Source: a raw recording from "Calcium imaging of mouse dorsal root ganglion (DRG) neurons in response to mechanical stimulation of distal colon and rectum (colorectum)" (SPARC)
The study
The authors image DRGs still connected to the mouse colorectum ex vivo, to find which sensory neurons respond to distension, mucosal shear and chemical stimuli, and where they lie.

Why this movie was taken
It is one of many recordings made to survey responses ganglion by ganglion, and was not chosen for what it shows. It films the L6 DRG of a female mouse (15.7 weeks, saline group). VGLUT2 neurons express GCaMP6f (brighter when calcium rises); only a small share of a ganglion's neurons serve the colon. The stimulus, read from the file name, is fluid flow along the colorectal lining (20-30 ml/min in the protocol); onset times are not recorded. Top: widefield fluorescence, reduced in size. Bottom: the same field aligned, showing each spot's rise over baseline relative to its surroundings (black none, white 4%), lightly smoothed. This panel hides field-wide changes; movement, focus shifts or debris can light it up, and rings or crescents are probably dust. 175 frames, one in 12 kept, span about 35 s (timed from this mouse's other recordings), so brief events can be missed. Scale not recorded.

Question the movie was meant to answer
Do any neurons in this ganglion change their calcium signal during the mucosal shear recording, and if so, which, when and for how long?

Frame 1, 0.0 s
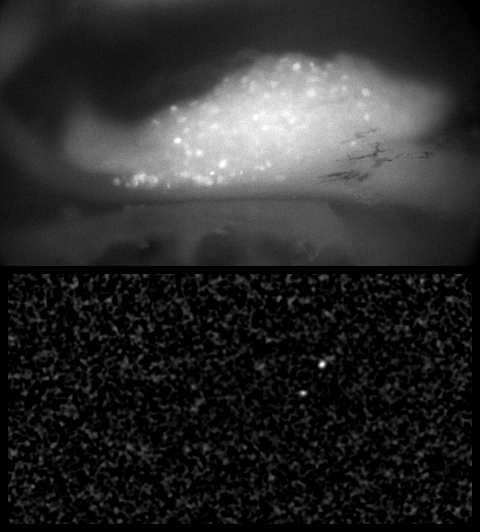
This L6 dorsal root ganglion holds the cell bodies of sensory neurons, each sending one axon branch to the periphery and another to the spinal cord. The ganglion fills the swollen middle of the tissue, tapering at both ends into what are probably root and nerve, and its VGLUT2 neurons appear as round GCaMP6f-bright somata over a haze from out-of-focus cells. Static brightness reflects indicator content, depth and resting calcium together, so the brightest cells, such as the row along the lower edge, are not necessarily active.

Fluid shear on the colorectal lining should open mechanically gated channels in suitable afferent endings. Spikes travelling up the axon can invade the soma, where voltage-gated calcium channels admit calcium and GCaMP6f brightens. Because few L6 neurons serve the colon, any response should be sparse.

Most of the ganglion is at baseline, but two compact, soma-sized spots, close together inside the ganglion body, already stand above theirs, the upper one more strongly. They are probably two neurons with raised calcium, and neither has the ring or crescent shape expected of dust. With flow onset unknown, they could be firing spontaneously, recovering from earlier activity or already answering shear; their time course should help separate these.

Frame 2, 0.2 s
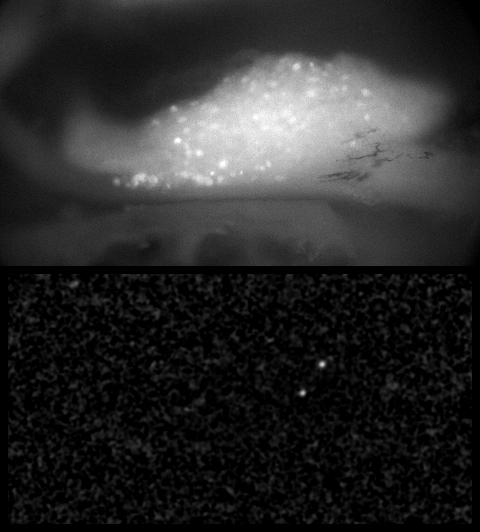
The same two neurons still hold raised calcium 0.2 s later, and no other cell in the ganglion has clearly joined them. Both signals stay in place and soma-sized, which makes random noise unlikely and favours real calcium elevations. The upper cell has lost about a fifth of its signal while the lower one is essentially unchanged, so the two are closer to equal. One interval with a noisier first frame is too little to prove it, but the upper cell may already be clearing calcium from earlier activity.

Persistence over 0.2 s says little about ongoing firing: in other neurons, GCaMP6f signals outlast a spike burst by a few tenths of a second or more, because calcium must be pumped out or buffered and then released by the indicator. The brightest resting cells along the lower edge remain at baseline, supporting the view that static brightness is not activity. A faint patch beyond the ganglion is probably not neuronal.

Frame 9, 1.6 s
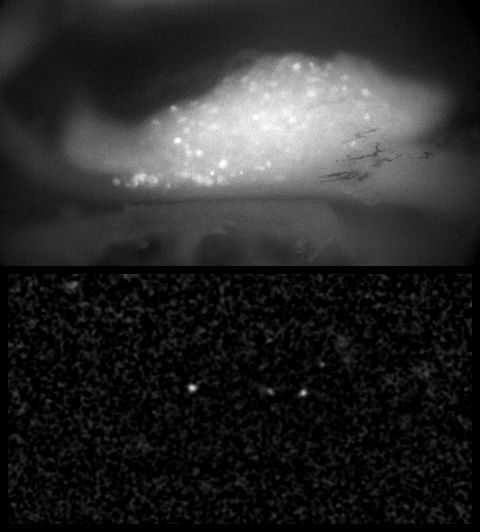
Several sensory neurons now switch on briefly, so the calcium activity is sparse and mostly staggered. The upper cell of the original pair decays smoothly to about a third of its starting signal by 1.6 s, which fits calcium clearance and GCaMP6f unbinding after firing stops. Its lower neighbour stays raised, but with small fresh rises near 0.8 and 1.6 s, so it is probably firing again and again, with spikes arriving before the last calcium load has cleared.

Meanwhile, a third cell nearer the ganglion's upper edge rises to a peak at 0.8 s and is nearly clear by 1.6 s. A fourth, beside the persistent one, and a fifth, in the half of the ganglion that narrows, then rise together from 1.2 s. The fifth becomes the strongest signal, and its unsmoothed fluorescence jumps within a single 0.2 s step. One or a few spikes opening somatic calcium channels could do this: in this type of preparation single action potentials give resolvable transients (PMC6513768).

Fixed, soma-sized spots argue against tissue movement. The fourth and fifth cells could share a trigger, but one coincidence may be chance, and without the flow onset shear and spontaneous firing look alike.

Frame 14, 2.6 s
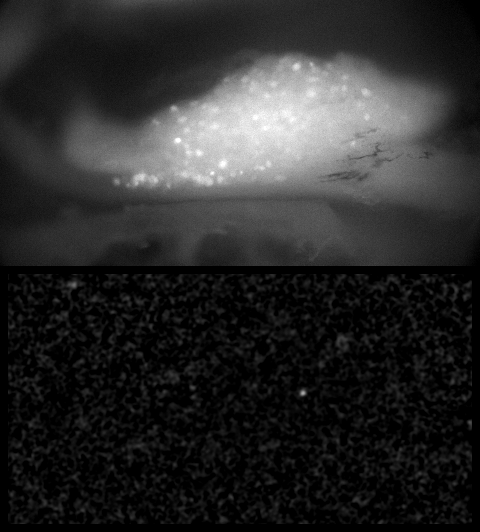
The ganglion is quietening: brief calcium transients are ending and no new neuron has clearly joined, leaving one cell strongly active. The fifth neuron, in the narrowing half, falls steadily from the strongest signal to about a third of it over a second, with a half-time near 0.5 s, much slower than its rise. That asymmetry fits one or a few spikes that load the soma quickly, followed by slower calcium extrusion and GCaMP6f unbinding. The weak fourth cell also returns to baseline by about 2.0 s, and the last trace of the original upper cell disappears.

The lower cell of the original pair has stayed raised throughout, now for at least 2.6 s. It dips at 2.0 s and rises again at 2.4 s, continuing the small rises about 0.8 s apart. Each upturn needs new calcium entry, so repeated firing is much likelier than slow clearance. If flow is already on, this neuron could be a sustained shear responder, but continuous spontaneous firing would look the same.

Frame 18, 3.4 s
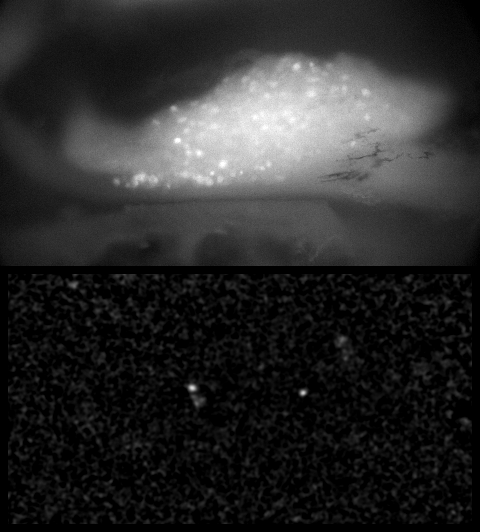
Activity in the ganglion picks up again after the lull, as two adjacent somata in the narrowing half load with calcium. The upper one occupies the position of the fifth neuron, so that cell is firing a second time, about 2 s after its first transient. It rises between 3.0 and 3.4 s to the same peak as before, as a stereotyped event such as one spike or a fixed short burst would produce. Its lower neighbour emerges weakly at about 3.0 s and is more diffuse, so it may be a deeper, out-of-focus cell. The near-joint onset could reflect shared input or local coupling, which has been found between some neurons in inflamed mouse ganglia (PMC4602093), but a single pairing could be chance.

The persistent neuron dips clearly at 2.8-3.0 s, then recovers by half within 0.4 s. This requires renewed calcium entry, so slow clearance alone cannot explain its long signal. Near the upper edge, a faint, broad patch has risen slightly, perhaps from one or more deep cells. Most neurons stay quiet, so this sparse activity could be shear-evoked or spontaneous.

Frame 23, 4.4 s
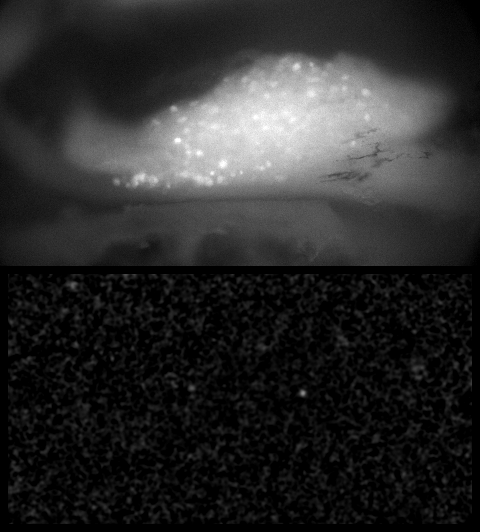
The adjacent pair in the narrowing half is clearing its calcium load, and the ganglion is quietening again. The upper soma, the fifth neuron, holds near its peak until about 3.6 s, then falls to a trace by 4.4 s, while its more diffuse partner is essentially back to baseline by 4.2 s. The fifth neuron has now risen and decayed twice to the same height and on the same time course, which fits one spike or a fixed short burst, followed by calcium extrusion and GCaMP6f unbinding. The pair's similar onset and overlapping decline keep shared input or coupling possible, but one episode cannot establish it.

The faint patch near the upper edge, raised since about 2.8 s, becomes rounder around 3.6-3.8 s and then fades. It lasts longer than the sharp transients, so it is probably one or more slightly out-of-focus neurons. A weak, diffuse rise toward the broad tapering end at 4.2-4.4 s is too close to noise to call.

The persistent neuron peaks again at about 4.0 s and is weaker at 4.4 s. Outlasting another set of transients with fresh rises favours continued firing, either sustained shear-driven or spontaneous.

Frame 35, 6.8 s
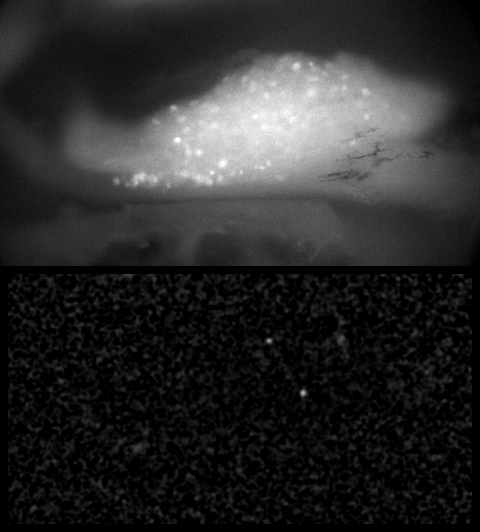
The previously persistent neuron now switches its calcium signal off and on. It weakens at 4.8 s, is lost in the background at 5.2 s, returns by 5.6 s, nearly disappears again at 6.4 s and is strong at 6.8 s. Each recovery comes within about 0.4 s, too fast for anything but new calcium entry, so the neuron is firing repeatedly with pauses between. Its two peaks are about a second apart.

The third neuron, nearer the upper edge and last active at 0.8 s, fires again: it emerges at 5.6 s, peaks near 5.8 s, dims at 6.4 s and rebounds by 6.8 s. The two cells' shared peaks could reflect common input, though a cell firing about once a second will often coincide with another by chance. The ganglion shifts slightly during the rebound at 6.6-6.8 s, but much brighter resting somata barely change then, so movement is unlikely to explain it.

The weak signal at the broad tapering end recurs between 5.2 and 6.0 s, then fades, and is too diffuse to assign to a neuron. Most somata stay quiet, and shear-evoked and spontaneous firing remain indistinguishable.

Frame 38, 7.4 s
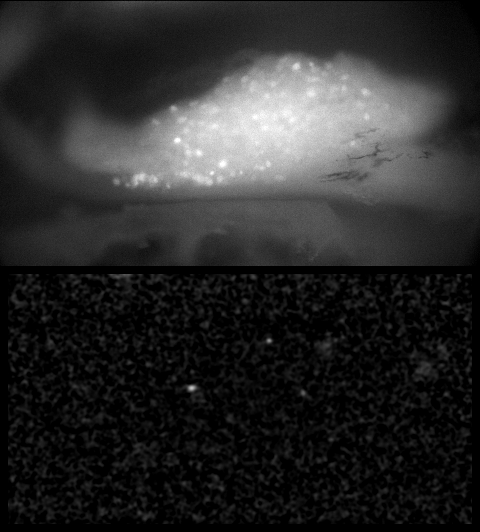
The fifth neuron fires a third time while the persistent cell and its upper-edge companion clear calcium, so activity is still passing between individual cells. The fifth neuron, in the half where the ganglion narrows, is at background until 7.0 s, faintly raised at 7.2 s and the strongest signal by 7.4 s. This fast rise, about 4 s after its second transient, again fits one or a few spikes opening somatic calcium channels. Its diffuse lower neighbour, which rose with it at 3.0-3.4 s, stays silent this time, so the two are not tightly coupled.

The persistent neuron fades steadily from its 6.8 s peak to a weak trace, probably another pause in firing. Its companion nearer the upper edge peaks slightly later, at 7.0 s, and decays more slowly, still clear at 7.4 s. The lag and the different decay suggest the two somata were loaded separately.

Diffuse patches near the upper edge and at the opposite tapering end could be deep cells or slight tissue movement. Staggered onsets still do not separate shear responses from spontaneous firing.

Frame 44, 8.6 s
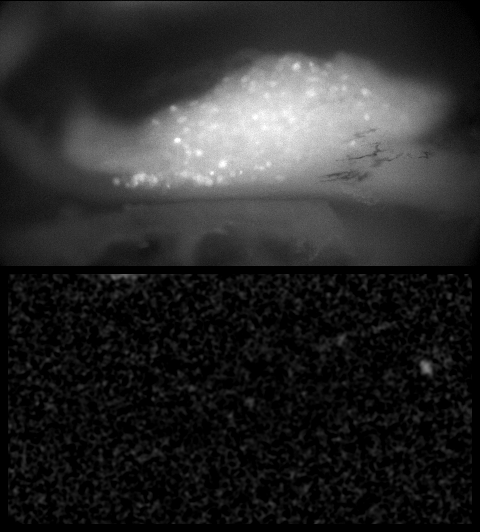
Earlier transients are ending and activity is shifting to another part of the ganglion. The fifth neuron, in the narrowing half, peaks at 7.4-7.6 s, then decays to almost background by 8.6 s, a fast rise and slower clearance like those of its first two transients. The persistent neuron fires again, strengthening from its weak trace to a peak around 7.8-8.0 s and vanishing by 8.6 s. This peak comes about a second after the last, as did the one before, so the cell is probably firing at roughly one event per second. Its upper-edge companion only fades meanwhile, so the two are not locked together. A weak soma-sized spot above the bright lower-edge row appears at 7.6-7.8 s and quickly dims, probably a small transient.

At the opposite tapering end, the diffuse patch sharpens from 8.0 s and is now the strongest signal within the ganglion. Its gradual rise and broad, elongated shape could mean one or more deep, out-of-focus neurons, but the tissue shifts slightly at about this time, so movement remains possible. Nothing yet ties these staggered events to shear.

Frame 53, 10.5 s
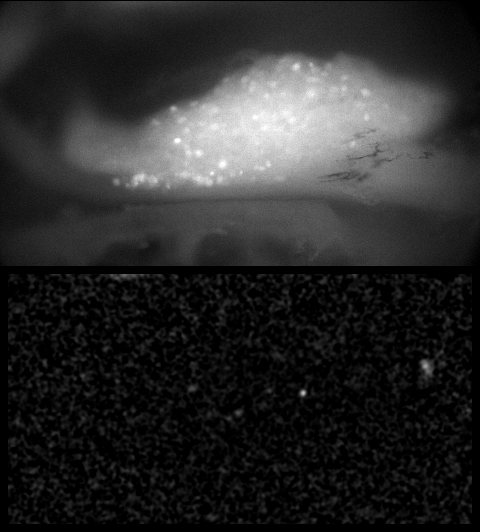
After the lull, several neurons in the ganglion body fire again, most of them cells already seen active. Three separate somata rise between 8.9 and 9.3 s. The central one is the persistent neuron, peaking at about 9.3 s, dimming by 9.7 s and climbing again from 10.1 s to become the sharpest signal at 10.5 s. That second rise means new calcium entry, and not slow clearance. The soma above the lower-edge row also recurs from about 9.3 s, and a third, toward the broad tapering end, joins weakly; both fade over the next half second or so.

The fifth neuron, in the narrowing half, is at background at 9.3 s, peaks at 9.7-9.9 s and is nearly gone by 10.5 s. This is its fourth transient, as tall as the earlier ones. The clustered onsets around 9 s need no shared trigger such as shear, because the persistent neuron is simply continuing its roughly once-per-second firing.

The diffuse patch at the broad tapering end stays raised for the full two seconds while changing shape. It outlasts the single transients, so it reflects sustained deep activity or slight tissue movement.

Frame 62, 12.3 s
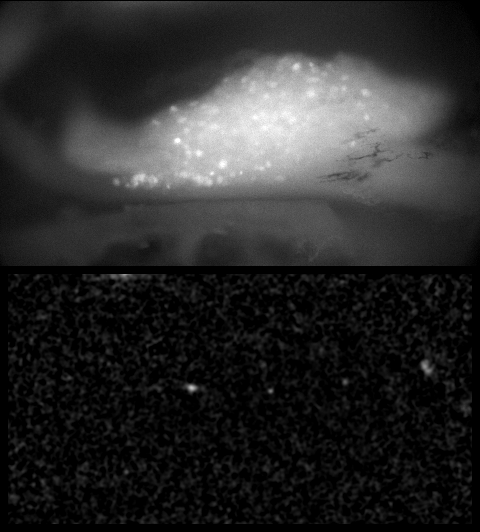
The persistent neuron falls silent while other sensory neurons take their turn. Its signal peaks at 10.7 s, weakens from 11.1 s, is almost gone by 11.7 s and reaches background by 12.1 s, as extrusion and GCaMP6f unbinding would produce. That ends more than 10 s of firing interrupted only by short pauses. The neuron toward the broad tapering end, weakly active near 9.5 s, overlaps with this decline, emerging around 10.9-11.1 s, peaking near 11.9 s and then dimming.

The fifth neuron, in the narrowing half, is at background at 11.7 s, strong by 12.1 s and still strong at 12.3 s, its fifth transient. The small soma beside the persistent neuron, the fourth cell seen at 1.2-1.8 s, rises with it at 12.1-12.3 s, as it did then. Two joint rises in well-separated somata would suit shared input better than local coupling, but could be chance. Repeated firing in individual cells suits shear-driven or spontaneous activity equally well.

The diffuse tapering-end patch persists without a resolvable soma beneath it, so deep neurons and local tissue movement both remain possible.

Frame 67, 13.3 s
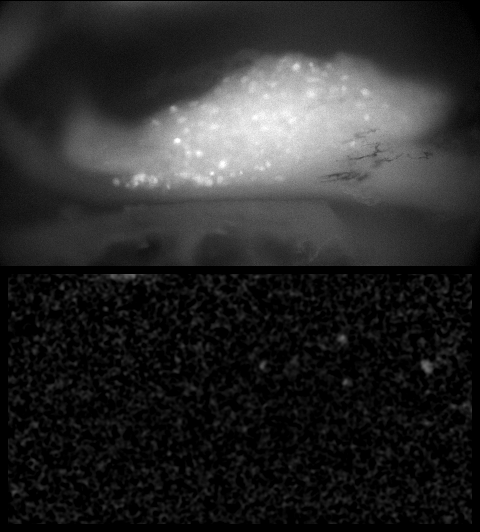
The persistent neuron stays silent while one transient is cleared and other sensory neurons load with calcium. The fifth neuron's latest transient falls steadily from 12.3 s to a trace at 13.1 s and is gone by 13.3 s. This decay of about a second, as in each earlier transient, fits extrusion and GCaMP6f unbinding once firing stops. The small fourth cell is lost by 12.7-12.9 s, so it probably fired only a spike or a few, or lies deeper.

A weak central soma emerges at 12.9 s, and another signal nearer the upper edge becomes distinct at 13.1 s; both remain raised at 13.3 s. The soma toward the broad tapering end, the one dimming at 12.3 s, instead strengthens slightly around 12.9 s and persists, suggesting some continued firing.

These small, staggered rises still give no sign of a common shear onset, and the silence of the formerly most active cell shows that firing is not simply building up. The diffuse tapering-end patch also persists, its origin unresolved.

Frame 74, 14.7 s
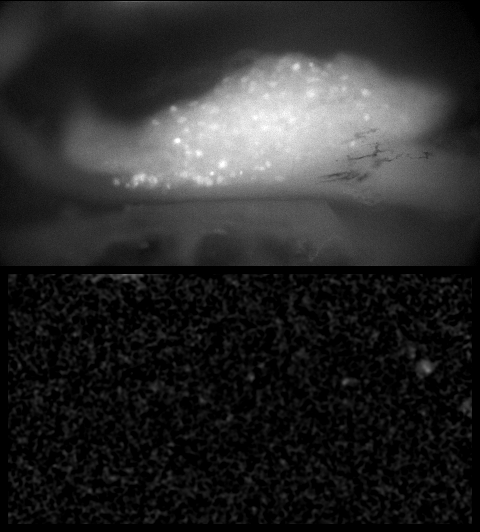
Weak, unsynchronised calcium loads continue, with some neurons clearing calcium as others load, while the persistent neuron remains silent. The upper-edge signal fades from 13.5 s and is lost by 14.1 s. A soma above the bright lower-edge row is barely detectable at 13.5 s, distinct by 13.7-13.9 s, then declines to almost background by 14.5 s, a fast rise and slower clearance that again fit one or a few spikes. It is the cell that fired at 7.6-8.0 and 9.3-9.9 s, so it too recurs at irregular intervals.

The weak central soma dims around 13.5-13.7 s, is clear again at 14.1-14.3 s, then fades, while a faint spot beside it at 14.5-14.7 s may be a neighbouring neuron. The soma toward the broad tapering end peaks near 13.7 s, disappears by 14.3 s and returns by 14.7 s, suggesting renewed firing.

The diffuse tapering-end patch broadens, with faint signals appearing around it. The ganglion as a whole is steady now, so only a local deformation or focus change could mimic this, and deep neurons stay equally possible. No common shear onset is evident.

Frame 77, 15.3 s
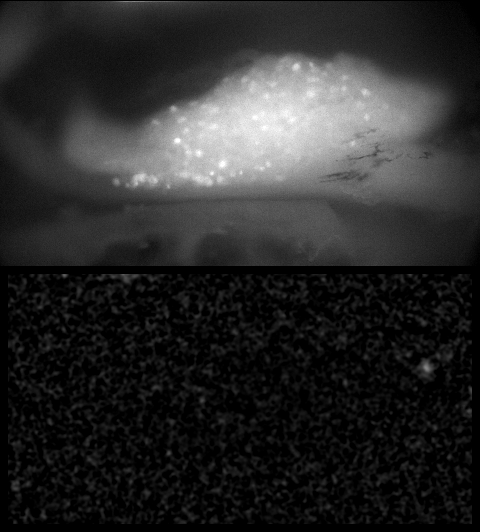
The ganglion enters another lull as the last clear burst is cleared. The soma toward the tapering end shrinks and dims from 14.7 s, is a faint point by 15.1 s and is lost by 15.3 s. This loss over about 0.5 s fits calcium extrusion and GCaMP6f unbinding after a short burst. The faint spot beside the central soma is gone by 14.9 s, so it was at most a few spikes, or noise.

Two weak, soma-sized points remain in the narrowing half of the ganglion: one in the body, present throughout, and one near the lower-edge row, visible only at 15.1-15.3 s. They hold their positions but barely exceed the background, so they are only candidate neurons with small calcium loads.

The diffuse tapering-end patch persists and becomes more compact as some faint signals around it fade; sustained deep activity and slight movement both remain possible. If flow is on, it is not recruiting a visible group of neurons at this moment.

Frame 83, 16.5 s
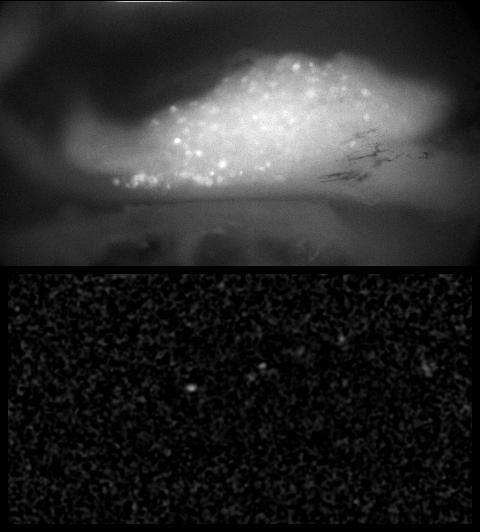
The lull ends as sensory neurons in different parts of the ganglion load with calcium in turn, nearly all of them cells that have fired before. Two signals in the half toward the broad tapering end, one near the upper edge and one deeper in the body, re-emerge together by 15.5 s and are clearest around 15.7-15.9 s. The deeper one is lost by about 16.1 s, while the upper one dips and then strengthens again by 16.5 s, so their onsets match but their firing or calcium clearance differs.

Two adjacent central somata follow at 16.3 s, one brighter than the other. The fifth neuron, in the narrowing half, then jumps from near background to the strongest signal within 0.2 s, as one or a few spikes opening somatic calcium channels would produce. This is its sixth transient, after more than 4 s of silence.

The faint candidate points from the lull disappear, leaving them unconfirmed. The diffuse tapering-end patch weakens from about 15.9 s, its origin still unresolved. Onsets spread over a second could reflect shear recruiting afferents gradually, but the same few cells recurring resembles the earlier irregular firing.

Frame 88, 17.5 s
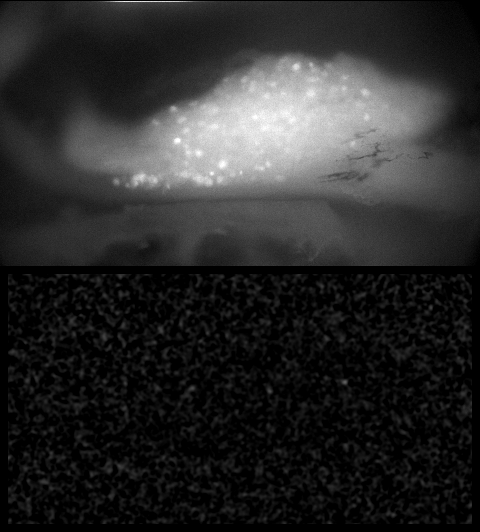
The cluster of transients is ending and the ganglion is sinking into another lull, with only weak calcium loads replacing those being cleared. The fifth neuron peaks at 16.7 s, then falls steadily to a trace by 17.5 s, again a jump followed by about 0.8 s of extrusion and GCaMP6f unbinding. Its six transients, at about 1.6, 3.6, 7.6, 9.9, 12.3 and 16.7 s, are nearly equal in height. Their intervals are 2.0-2.4 s or about twice that, so a slow rhythm with skipped beats is possible, though five intervals cannot establish one.

The two central somata fade by 16.9 s, and the upper-edge signal blurs into a faint patch before disappearing. The small fourth cell, beside the silent persistent neuron, is clear at 17.1-17.3 s and then dims, following the fifth neuron closely once more. The recurring soma in the body toward the broad tapering end reappears at 17.3 s and remains weakly raised, probably after only a few spikes.

The diffuse tapering-end patch is also lost by about 17.1 s, which leaves its origin unresolved. Recruitment has not built up after 16.5 s, so gradual shear recruitment now looks less likely for that cluster.

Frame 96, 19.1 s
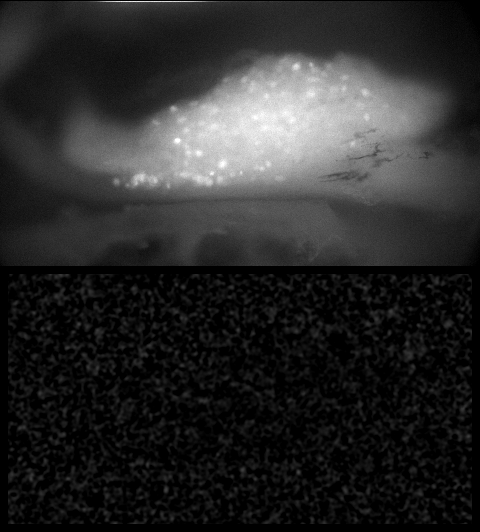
The persistent neuron fires again after about 6 s of silence, and three sensory neurons briefly hold raised calcium together before the ganglion falls almost silent. The soma in the body toward the broad tapering end, first raised at 17.3 s, dims at 17.7 s, strengthens again by 18.1 s and stays raised to 18.5 s, so it probably fired again after its first few spikes. The persistent neuron and a second central soma, nearer the narrowing half, emerge together at 18.1-18.3 s and remain compact at 18.5 s. By 18.9 s only a trace of the persistent neuron is left, and by 19.1 s no soma stands clearly above background.

The matched onset could reflect shared input, but the two cells are well apart and the third was already active. The ganglion holds steady in the field at this time, so movement is an unlikely cause. Their loss within about 0.4 s suggests small calcium loads, quickly cleared. A very faint patch near the tapering end returns, too diffuse to assign to a neuron. If flow is on, it is not sustaining visible firing now.

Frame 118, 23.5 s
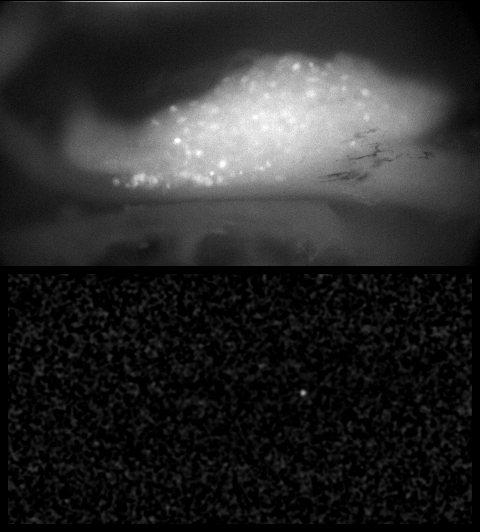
The persistent neuron now stands out with recurring calcium loads while the rest of the ganglion stays nearly silent. It is raised at 19.9-20.1 s, dims at 20.5 s, peaks near 21.1 and 22.3 s, weakens at 22.7 s and is strong again at 23.5 s. Peaks 1.0-1.2 s apart, each followed by partial decay, mean repeated calcium entry, probably single spikes or short bursts arriving about once a second. This is the pace it kept before its silence, so the same cell has resumed the same pattern, and the gap at 19.1 s was only a pause.

The small fourth cell beside it rises slightly earlier, at 19.5-19.9 s, and is gone by 20.5 s. A weak signal in the narrowing half lasts from about 20.7 to 22.7 s, and faint brief appearances follow near the upper edge and in the central body, probably a few spikes each. A focus shift would not brighten one soma alone. This neuron is a candidate sustained shear responder, but it was already firing this way at the first frame, and ongoing firing looks the same.

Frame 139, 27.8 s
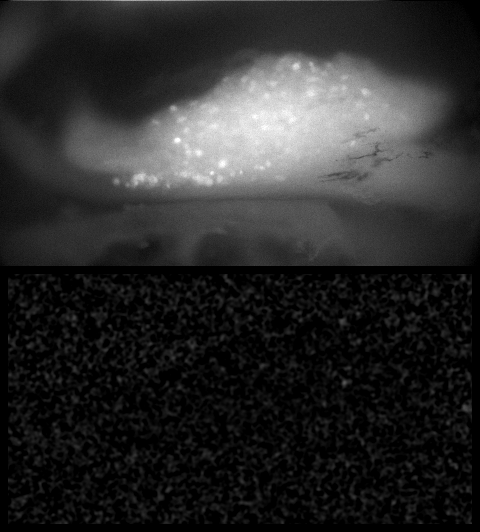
The persistent neuron falls silent again, ending about 8 s of firing broken by a brief pause near 19 s. It peaks at about 24.5 s, decays by 25.3 s, rebounds strongly at 25.7-25.9 s, is faint by 26.4 s and is lost at 27.0 and 27.8 s. Each rebound requires fresh calcium entry, and the peaks stay 1.0-1.4 s apart to the end, so firing stops rather than slowing down first. The loss fits extrusion and GCaMP6f unbinding, and this could still be only another pause.

Other neurons are active more briefly. One near the upper edge is raised at 23.9-25.5 s, and two weak adjacent spots appear just below it at 26.4 s. A soma in the narrowing half is clearest at 25.5-25.7 s. Another, near the upper edge toward the broad tapering end, is strong at 27.0-27.2 s and almost clear by 27.8 s, when the recurring soma deeper in the body toward that end appears weakly.

The persistent cell stays the most active neuron, but its stop cannot be tied to flow ending, and a similar stop near 11 s shows that it can pause by itself or with changes the movie does not report.

